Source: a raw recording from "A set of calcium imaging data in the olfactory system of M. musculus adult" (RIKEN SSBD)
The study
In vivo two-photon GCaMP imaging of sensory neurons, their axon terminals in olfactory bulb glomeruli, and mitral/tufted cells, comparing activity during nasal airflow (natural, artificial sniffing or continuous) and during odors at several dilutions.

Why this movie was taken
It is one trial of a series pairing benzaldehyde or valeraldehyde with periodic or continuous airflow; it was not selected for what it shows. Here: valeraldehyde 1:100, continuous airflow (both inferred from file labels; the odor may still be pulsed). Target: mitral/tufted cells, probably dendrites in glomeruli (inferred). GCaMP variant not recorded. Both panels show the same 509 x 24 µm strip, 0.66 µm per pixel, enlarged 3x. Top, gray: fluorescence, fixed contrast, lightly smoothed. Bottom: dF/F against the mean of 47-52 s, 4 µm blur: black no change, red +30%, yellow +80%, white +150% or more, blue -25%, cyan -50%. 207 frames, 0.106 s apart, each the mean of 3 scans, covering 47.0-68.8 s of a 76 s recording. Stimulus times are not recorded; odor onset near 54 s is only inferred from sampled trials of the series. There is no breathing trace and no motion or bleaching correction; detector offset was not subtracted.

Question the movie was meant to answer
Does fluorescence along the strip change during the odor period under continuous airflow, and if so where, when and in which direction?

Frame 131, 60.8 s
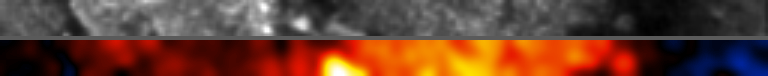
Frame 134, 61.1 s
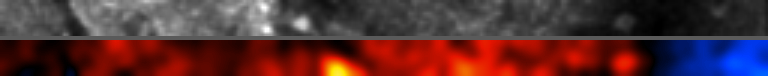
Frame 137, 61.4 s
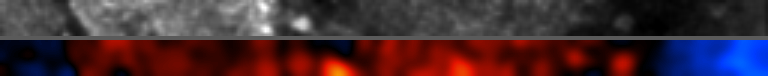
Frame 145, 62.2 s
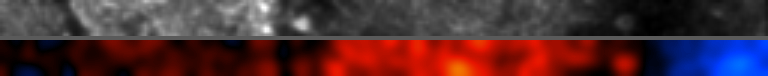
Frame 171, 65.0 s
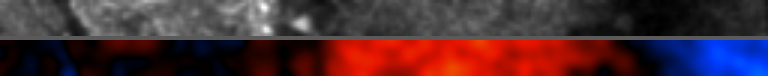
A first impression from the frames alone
Tufts excited by the odor flip into suppression that lasts at least 8 s. Seen: the far end follows every odor pulse. After the last pulse it crosses baseline near 60.7 s, falls in consecutive frames to about -20 to -25% by 61.1-61.4 s, and has only recovered to about -18% at 68.8 s. The first region stays above rest over the same period, and the bright neuropil stays near baseline. Losing stray light cannot push tissue below its own pre-odor level. My summary noted the same fall in a repeat trial and its absence in benzaldehyde trials. Inference: a stable tonic drive (spontaneous, airflow-driven or intrinsic firing) is switched off by preceding excitation, through long periglomerular inhibition, lost sensory release or a lasting afterhyperpolarisation. The long duration and the sign reversal in one glomerulus are the unusual parts. Depth is uncertain because detector offset was not subtracted.

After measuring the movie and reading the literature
Odor-excited glomerulus goes quiet for seconds afterward
In a mouse smell-processing center, one patch of what are probably nerve-cell branches brightens with each pulse of an odor and then drops well below its resting level for at least eight seconds in both recordings with that odor, and in none of four with another odor; after-effects of this kind have already been published.

The patch of neuropil at the far end of the strip is strongly driven by valeraldehyde. It rises with each of ten pulses about 0.59 s apart, with peaks that shrink from roughly +160% to +98%. When the pulses end it falls through baseline between 60.6 and 60.8 s, and all 76 of 76 remaining frames are more than three standard deviations below rest. In the dF/F panel the depth is 21-23%, easing to 19%; after removing the display's black level it is nearer 40%. The true depth depends on the unknown detector offset.

The fall occurs in 2 of 2 valeraldehyde trials and 0 of 4 benzaldehyde trials, of which only two share the continuous airflow. The two periodic benzaldehyde trials stay mildly low afterwards, by about 3-8%. No z-stack or inert fluorophore exists, so focus could be tested only indirectly: contrast and edge sharpness at the far end do not change, every pixel falls, none is clipped, and the shift is at most 0.15 pixel in the main movie and 0.3 in the repeat. Most neighbours are at or above rest, which excludes bleaching and lost scattered light; the dark band falls too, and in the repeat two regions lie 2-3% low. Blur, averaging and excerpting are the same in all movies and could not make the fall, though the excerpt ends before recovery.

Shared fluctuation between the halves of the patch drops to 0.14 and 0.06 of its variance, where dimming alone would leave 0.39 and 0.36; other regions show no such loss in these trials. Against an odor-specific reading, it also drops in all four benzaldehyde trials, to 0.39-0.62, and the pre-odor window itself varies by 0.61-1.94 between halves. I infer that ongoing activity is reduced, more so after valeraldehyde; that it is neural is untested.

The observation is confirmed. The interpretation holds in part: a tonic drive being reduced is plausible, but sensory adaptation, lasting inhibition and intrinsic after-effects all remain. 'Flip' goes beyond the data, since the response was already declining during the odor.

It is not new in kind. A 2026 study of mitral/tufted dendrites in mouse glomeruli reports that glomeruli excited by an odor are suppressed after it, and the reverse, with after-effects lasting several seconds. That covers duration and sign reversal. Paired glutamate and calcium imaging finds that mitral/tufted suppression usually accompanies reduced glutamate, a plausible cause here. The source paper could not be read. What remains is a clean example under continuous airflow in one patch, from two trials.

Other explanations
1. Bleaching: would be monotonic and present in every trial; the fall is local, takes about 0.7 s and partly recovers. 0.01.
2. Focus or tissue movement: contrast and edge gradient at the far end are unchanged, all pixels fall, and shift is at most 0.15-0.3 px; but Val_5 has a 0.3 px (0.6 um) local drift, pattern correlation is 0.96 against 0.998 for baseline halves, and there is no z-stack, so a small axial part is possible. As main cause 0.05.
3. Loss of scattered light from the first region: that region is above rest, so its scatter would add light. The dark band's fall may be light from the far end. 0.01.
4. Display processing. Blur, 3-scan averaging and contrast are the same throughout and in all six movies; there is no clipping at the far end; both panels agree. The choice of 47-52 s baseline sets the percentage, and the excerpt ends before recovery, so total duration is unknown. Could not create the fall. 0.01.
5. High state before the odor: baseline is steady and both trials fall alike. 0.02.
6. Within the biology (judgements, not measurements): (a) sensory adaptation or loss of tonic release 0.4; (b) lasting periglomerular/granule or feedback inhibition 0.4; (c) intrinsic afterhyperpolarisation or calcium extrusion 0.2.

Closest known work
Nearest: PMC13066794 (opened, passages): two-photon imaging of mitral/tufted dendrites in glomeruli of Thy1-GCaMP6f mice, 5 s odors. ON and OFF responses anticorrelated (median angle 123.8 degrees); the text says this arises from suppression of ON-responding glomeruli in the OFF period and of OFF-responders in the ON period, with persistence for several seconds, and mentions rebound excitation after suppression. Same: cell type, direction, duration, sign reversal. Differs: airflow there not checked; here flow was continuous and odor pulsed. Left as new: only the description of reduced shared resting fluctuation, in 2 of 2 trials and to a lesser degree after the other odor too.
PMC8059884 (opened, passages): glutamate and calcium in the same glomeruli; biphasic glutamate responses in 3.5% of pairs (26/748), and mitral/tufted suppression nearly always accompanied by reduced glutamate. Measured during the odor up to 0.5 s after it. Favors loss of excitatory drive.
PMC4463813 (abstract opening only): afterhyperpolarisation in mitral cells; a candidate mechanism.
Patterson et al. 2013: cited in PMC8059884 passages; not read.

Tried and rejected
Asymptote of each inter-pulse decay, to see when suppression starts: values scatter from -0.43 to +0.72; unresolved.
Detector offset: only the gray black level relative to raw zero was recovered (about 0.09 gray units), not the true offset.
A regular rhythm at rest: the 1.1-1.3 Hz peak in continuous-flow trials holds only 11-17% of the power; no rhythm established.
Valeraldehyde-specific loss of fluctuation: rejected as stated, since 4 of 4 benzaldehyde trials lose some.
'All neighbours at or above rest': rejected, since the dark band falls, and in Val_5 the left end (to -3%) and the small cell (-2%) are slightly low.
Resting brightness between airflow modes: trials differ in opposite directions in two regions, so plane may have changed; not used.
Not available: periodic airflow with valeraldehyde, other dilutions, the last 7 s.

